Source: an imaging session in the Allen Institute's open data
# Bright cells near the top of visual cortex fire when their part of the world is blank

The most conspicuous neurons in this mouse's upper visual cortex are switched off by high-contrast patterns. They lie scattered 130–150 µm below the surface, solid and brilliant among hundreds of dim, ring-shaped neighbours. They are most active while the mouse runs in front of a blank grey screen. A drifting grating removes about nine tenths of their activity, and every grating tested suppressed them. Even a small patch will do it, provided it falls on the spot in the visual field that excites the surrounding cells.

These cells thus carry something like a photographic negative of the local visual signal, with a strength set by arousal. They resemble a well-known class of inhibitory neuron, although this mouse was bred to label excitatory ones. Their behaviour is clear, but their identity is not.

## The circuit and the experiment

Layer 2/3 of primary visual cortex receives visual input from layer 4, combines it with feedback and signals about the animal's state, and passes the result to other cortical areas. Most of its neurons are excitatory pyramidal cells that fire rarely and selectively. Inhibitory cells hold them in check. Two kinds matter here: somatostatin cells, which strong visual patterns excite, and VIP cells, which running excites. These two kinds inhibit each other.

The mouse was a 140-day-old female in which neurons expressing both Cux2 and Camk2a, mainly upper-layer pyramidal cells, made the calcium indicator GCaMP6f. Four sites in primary visual cortex, each 400 µm across, were imaged about 11 times a second for 68 minutes. Each site had an upper plane at 130–150 µm and a deeper plane at 230–250 µm. Together they held 724 usable cells, with no sign that any appeared in two planes.

The mouse had no task. For ten minutes it saw small grating patches back to back, each for a quarter of a second at one of 81 positions. After ten seconds of grey came 1,500 large gratings, each lasting one second and followed by 1.25 seconds of grey. These covered 100 combinations of four orientations (each drifting one way), five stripe widths and five drift rates. Contrast was always 80%; exact stimulus sizes were not recorded. The mouse ran for 51% of the session, typically at 34 cm/s, in long bouts separated by long rests.

Below, "activity" means firing inferred from calcium, and an "event" is a sharp calcium rise clearly above the noise. Single spikes are probably often missed.

## What the cells did

### 1. A few bright cells dominate the upper planes

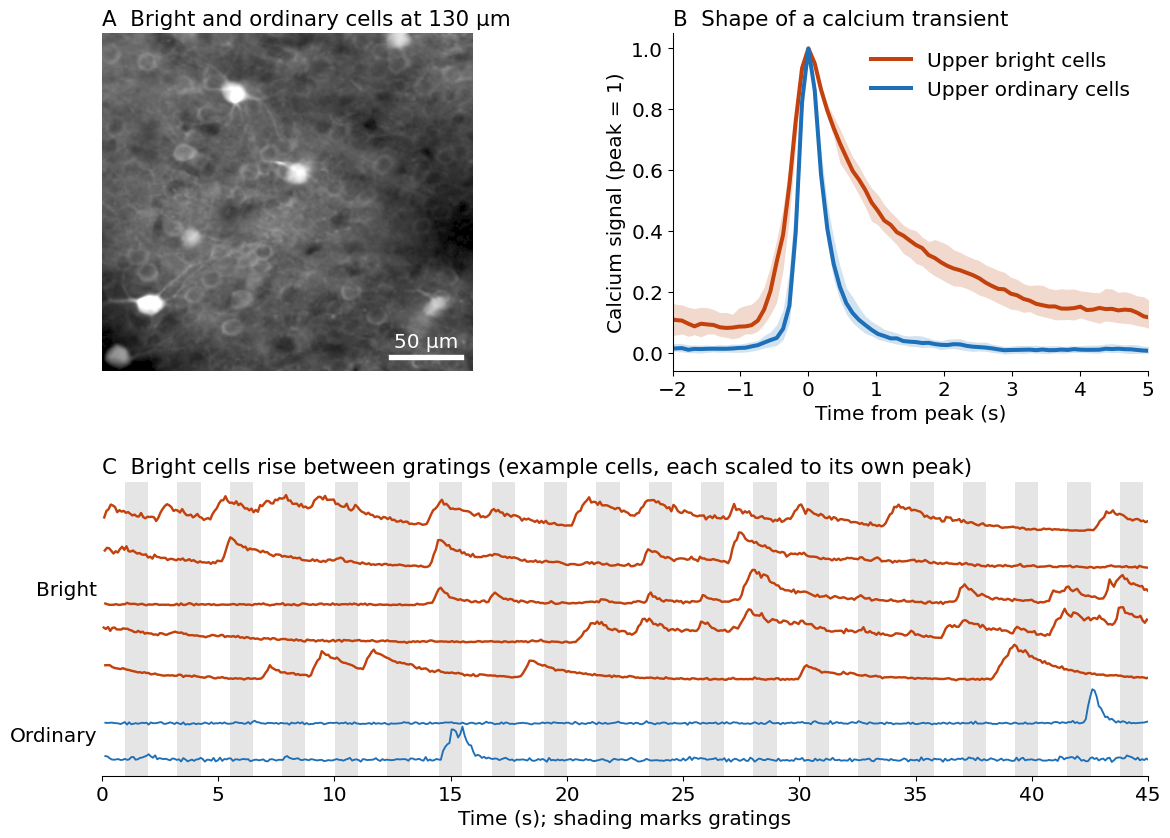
A cell normally keeps the indicator out of its nucleus and so looks like a ring. Here 43 cells had filled centres and were more than twice as bright as the tissue around them. Of these, 29 lay in the upper planes, four to ten at each site, and several showed dendrites radiating in different directions (panel A). They were singled out by appearance alone. "Bright cells" means these 29 unless the deeper ones are named, and "ordinary cells" means the 681 that did not stand out in this way.

The bright cells were about 16 µm across, against 13 µm for their ordinary neighbours, though glare may exaggerate the difference. Their calcium transients took a median of 0.92 seconds to fall by half, against 0.23 seconds (panel B). They made up 8% of the cells detected in the upper planes but produced 48% of the events there. The median bright cell had 4.4 events a minute and the median upper ordinary cell about 0.1. Events are easier to see in a bright cell, so the true gap in firing is probably smaller.

The bright cells did not fire as a chorus. About 12% of them had an event in a typical grey interval (panel C shows examples). Once running, pupil size, eye position and the preceding grating were allowed for, pairs at the same site correlated at only 0.03. They share the conditions under which they fire, but each picks its own moments.

The slow transients probably reflect a heavy load of indicator, which buffers calcium, and perhaps also prolonged bursts of spikes.

### 2. Every grating suppresses them

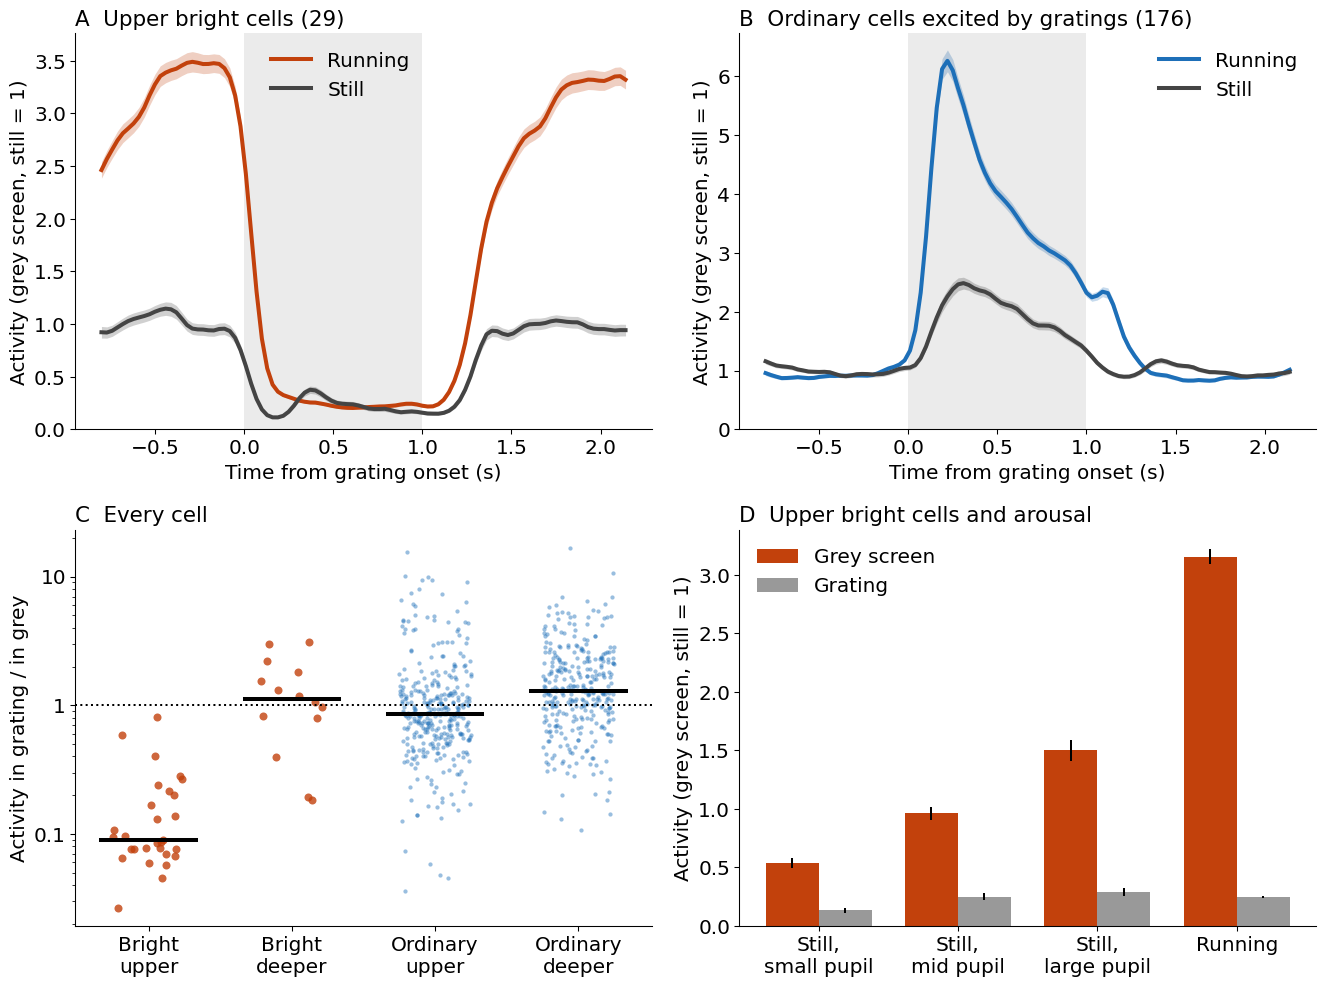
Gratings significantly suppressed 27 of the 29 bright cells and excited none. In the median cell, activity during a grating was 9% of that in the preceding grey (panels A and C). The fall was essentially complete within 0.15 seconds, give or take an imaging frame, and lasted as long as the grating did.

All 100 gratings worked. The most effective left 4% of the group's activity and the least effective left 33%. Orientation hardly mattered. Stripe width and drift rate mattered a little: the coarsest stripes left 7% and the finest 16%, while middling drift rates left 8% and the slowest 15%.

This is not a product of removing background glow. Uncorrected fluorescence fell in 28 of the 29 cells, and about eight times further in the cell bodies than in the tissue around them. Nor does it follow from the mouse's reactions. The coarsest gratings did slow the running mouse by 14 cm/s, and the finest narrowed its pupil by 5%. But the finest did not slow it, the coarsest barely moved the pupil, and both suppressed the cells. Gratings also cut activity by 78% when the mouse was still.

Such fast and unselective suppression suggests inhibition that pools many differently tuned neighbours. Each pyramidal cell responds to few gratings, but every grating excites some of them, so an inhibitory cell that summed their output would respond to all. This mechanism is an inference; inhibition was not measured.

### 3. The suppression has a receptive field

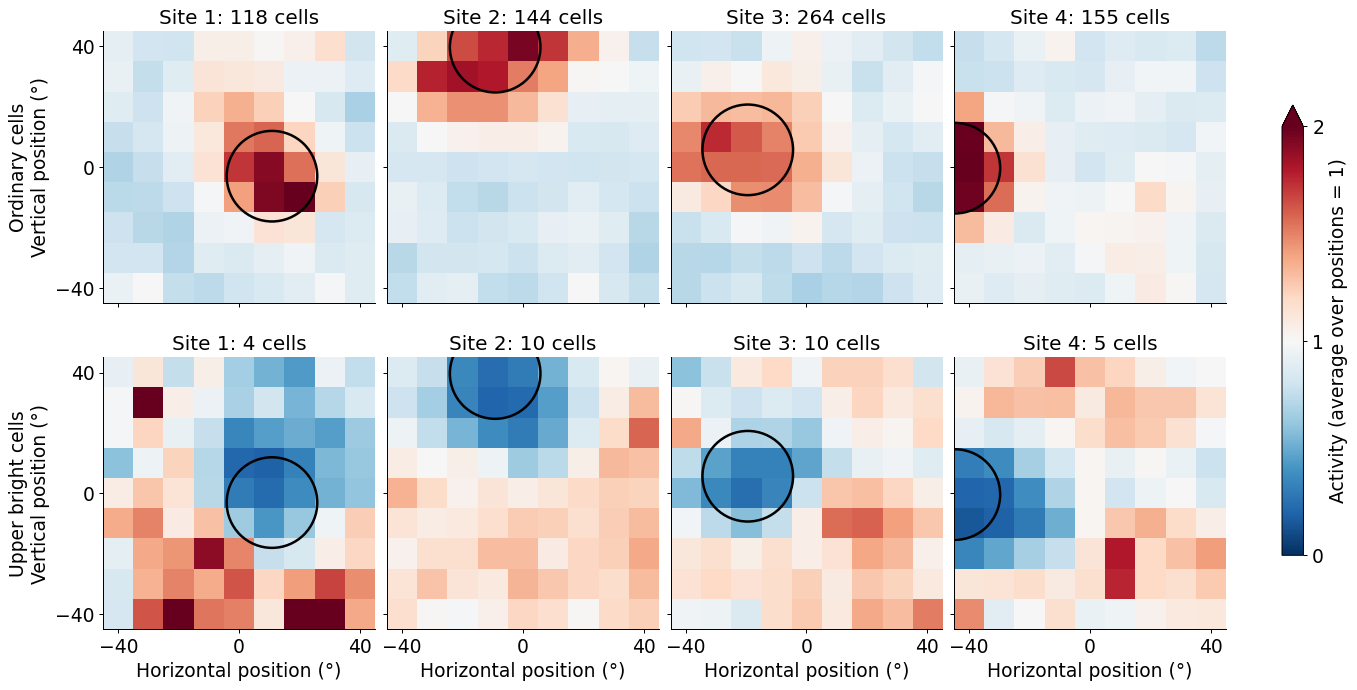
Each site looked at a different part of the screen. The top row shows where a small patch excited the ordinary cells, with a circle marking that spot. The bottom row shows the bright cells at the same sites. At all four, a hole in their activity overlaps the circle.

A patch within 15° of the local spot cut the bright cells' activity to 19% of its level with distant patches. The same patches roughly doubled the activity of ordinary cells. Suppression was individually significant in 23 of the 29 bright cells, and none was significantly excited. It also showed in uncorrected fluorescence. A brief small patch was therefore nearly as effective as a large grating.

The effect faded with distance. Patches 10–20° away left 30% of the activity, those 20–30° away left 61%, and those 40–50° away left 87%. The suppressive fields of the four groups were 32–52° wide at half depth, compared with 25–43° for the pooled excitatory fields of the ordinary cells. These widths include the patch itself and any eye movements, and two sites' fields ran off the mapped area. The centres of the two kinds of field lay 2–17° apart, with the largest offsets at the two sites with the fewest bright cells.

This is the strongest evidence that the suppression is a visual computation. A startle, a movement of the brain or stray screen light should affect the four sites together. Instead, a patch that silenced the bright cells at one site left those at a distant site firing. The likely source is inhibition recruited within the same small region of cortex, although the cells could also be losing an input that is itself suppressed by contrast.

### 4. Arousal drives them mainly while the screen is blank

On a grey screen the bright cells were 3.2 times as active during running as during rest. During gratings the factor was just 1.1, so vision left them at about the same low level in either state (panels A and D of the second figure). Running significantly raised grey-screen activity in 21 cells and lowered it in four, so the group is not uniform. The boost appeared in every quarter of the grating block, ranging from 2.2-fold to 4.4-fold.

Locomotion was not required. While the mouse sat still, bright cells were 2.8 times as active on grey when its pupil was in the largest third of its resting range as in the smallest. The faint activity left during gratings also doubled. From quiet rest to running, their grey-screen activity spanned almost a sixfold range.

The 176 ordinary cells that gratings excited showed the complementary pattern (panel B). Running doubled their activity during gratings and left their grey-screen activity almost unchanged, at 0.94 times the resting level. Running therefore strengthened two opposite signals: one for the presence of a pattern and one for its absence.

Acetylcholine is a plausible driver, since cholinergic axons in visual cortex are known to signal locomotion. The simplest account is that arousal supplies a steady excitation to the bright cells and visual inhibition is strong enough to override most of it.

### 5. Most recover without a rebound, and the first gratings left a longer mark

When a grating ended, the bright cells took about 0.33 seconds to regain half their activity. Most then kept climbing: 19 of the 29 were clearly more active late in the grey interval than early. Only three clearly overshot and then subsided, as did 2–3% of ordinary cells.

Their firing between gratings is therefore mostly not a response to the grating's disappearance. In the ten seconds of grey before any large grating had been shown, with the mouse running, they were as active as in the average later running interval.

The switch from patches to large gratings had a further effect. For the first 30 seconds, bright-cell activity in the grey intervals was only 42% of its level over the previous two minutes, and it fell in 25 of the 29 cells. That earlier level was high, having doubled since the session's first minutes, but the drop was abrupt. Over the next two minutes activity averaged 68%, and only about half the cells remained lower. Behaviour changed little at the switch: running slowed from 38 to 32 cm/s and the pupil changed by 1%. Meanwhile the deeper ordinary cells were about 1.7 times as active during those first gratings as a few minutes later.

A strong new stimulus may recruit extra inhibition that outlasts each presentation and then wanes as the circuit adapts. The switch happened only once, so this remains a suggestion.

### 6. Most deeper bright cells behave differently

The 14 bright cells in the deeper planes were also filled and fairly slow, with a half-decay of 0.55 seconds. Yet gratings suppressed only three and excited three. As a group they were neither suppressed by local patches nor boosted by running. The three suppressed cells, however, were among the six brightest and had unusually slow transients, so the upper class may extend sparsely to this depth.

Suppression was not exclusive to bright cells. Gratings suppressed 147 ordinary cells, or 22%. These were a mixed group: local patches suppressed some and excited nearly as many. Some may be dim members of the bright cells' class. Others may be conventional cells that like a small stimulus and are inhibited by a large one.

Ordinary cells also seemed to differ with depth, with 28% suppressed in the upper planes and 14% in the deeper ones. That difference did not survive a stricter removal of background glow, which gave 17% and 19%. The same treatment left 26 of the 29 bright cells suppressed. The depth difference thus holds for bright cells and is doubtful for the rest.

### 7. The ordinary cells keep a sparse, stable code

The ordinary cells did what is expected of layer 2/3. Some 68% distinguished among the gratings better than chance. A typical tuned cell reached half its best response for only three of the 100. Preferences covered the whole range of stripe widths, and 42% of tuned cells preferred the slowest drift, one cycle per second.

Large events were rare. Fewer than 1% of ordinary cells had one during an average grating, and the busiest tenth of the cells produced 44% of all their events.

Preferences were noisy but changed little. A tuned cell's response profile across the 100 gratings had a median correlation of 0.43 between the two halves of the grating block, against 0.45 between alternating trials. Its best grating had the same orientation in both halves 52% of the time, against 53% for alternating trials and 25% by chance. The population was far more dependable than its members. Its activity patterns from one half identified orientation on 82–85% of single trials in the other half. Stable wiring and a high firing threshold would give fixed preferences with erratic single responses, though imaging noise also contributes.

### 8. Six deeper cells became stuck at high calcium

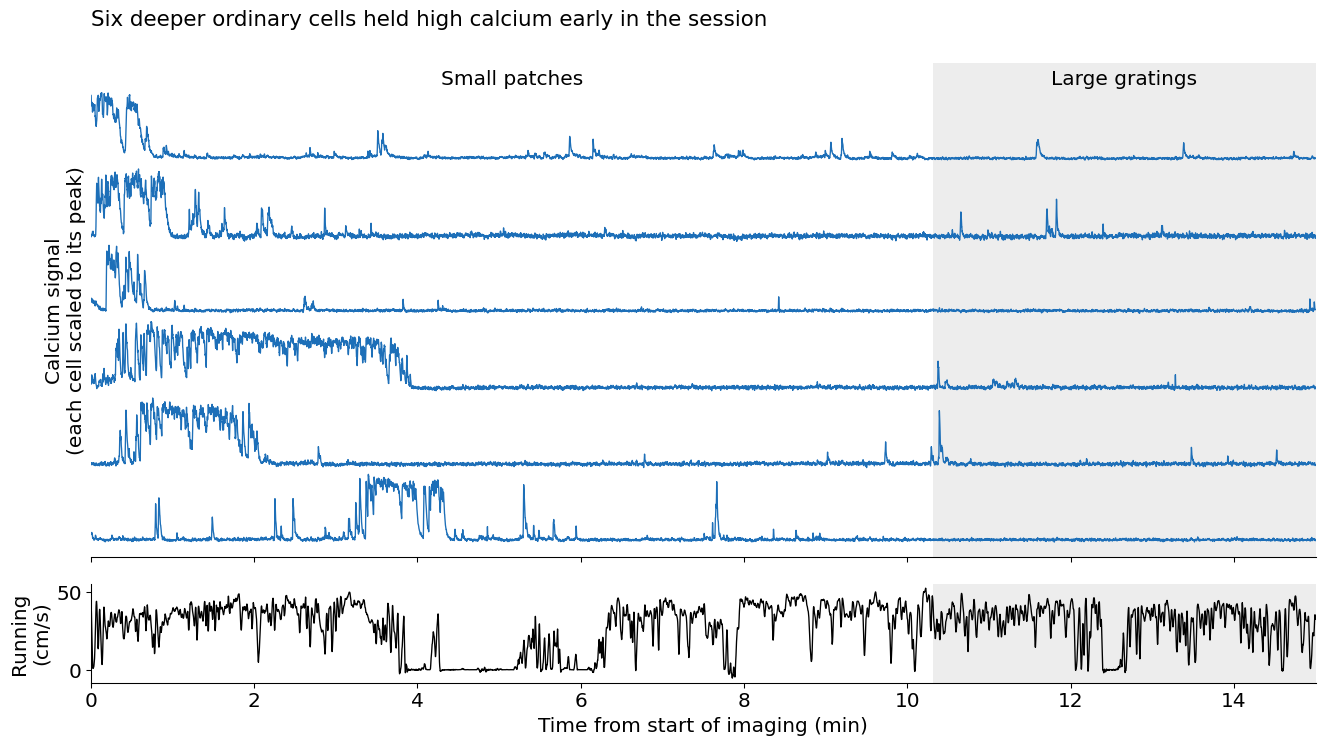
Early in the session, six ordinary cells at three sites held very high calcium, with brief dips, for between 29 seconds and 3.5 minutes. Their neighbours' transients typically halve in a third of a second. All six lay in the deeper planes. One was already high when imaging began, four followed within 35 seconds and the sixth at just over three minutes. The longest plateaus were all early, but two other deeper cells had similar ones of about 25 seconds, at 43 and 67 minutes.

The plateaus began and ended at different times, and some ended while the mouse ran on, which argues against a shared movement artefact. All six cells later produced ordinary brief events, and four were tuned to gratings. Some mouse lines carrying this indicator gene have widespread epileptiform discharges (Steinmetz and colleagues, 2017), but these episodes were confined to single cells. At no time did more than about 2% of ordinary cells begin an event together.

One guess is that strong neuromodulation at the start of the session tipped a few pyramidal cells into self-sustained firing. A passing reaction to the laser or to the first patches is also possible.

## What are the bright cells?

Other work offers three candidates.

They could be VIP interneurons or close relatives. VIP cells in this area have high spontaneous activity and are driven by running, and many are suppressed by high-contrast gratings of every direction. Such suppression was rare in Cux2 cells in the same study (Millman and colleagues, 2020). But VIP cells are excited by some faint gratings, untested here, and by very small ones (Dipoppa and colleagues, 2018), whereas the patches used here suppressed the bright cells. This mouse's genetic design should also largely restrict the indicator to excitatory cells.

They could be a superficial kind of pyramidal cell. Visual motion hyperpolarises some excitatory cells in layer 2/3, and such cells have been proposed to signal that the visual flow expected from running has failed to arrive (Jordan and Keller, 2020). A running mouse facing a blank screen is in that situation. But the bright cells also followed pupil size in a motionless mouse, and four drift directions spanning 135° silenced them about equally. That looks more like arousal opposed by contrast than a precise prediction of motion.

Finally, they could be cells altered by too much indicator. A filled nucleus is a recognised sign of poor cell health (Dana and colleagues, 2014), and overload may well explain their slow signals. It does not readily explain orderly suppressive receptive fields, or why most filled cells 100 µm deeper behaved differently. The possibilities can also combine: a naturally very active cell type might be the one that accumulates the most indicator.

This is one session in one mouse, and nothing in it shows which transmitter the cells release. The focus also appears to have drifted: measured above the surrounding glow, the resting brightness of most bright cells changed more than twofold, some up and some down. Their slow changes over the hour therefore cannot be trusted, although their suppression was strong in every quarter of the grating block.

Whatever their identity, these cells show that a featureless part of the visual field is not met with silence in the cortex. In this mouse, each sampled region contained a few cells that were active while their part of the scene was empty, more so the more alert the animal was, and that stopped almost at once when a strong pattern appeared there.

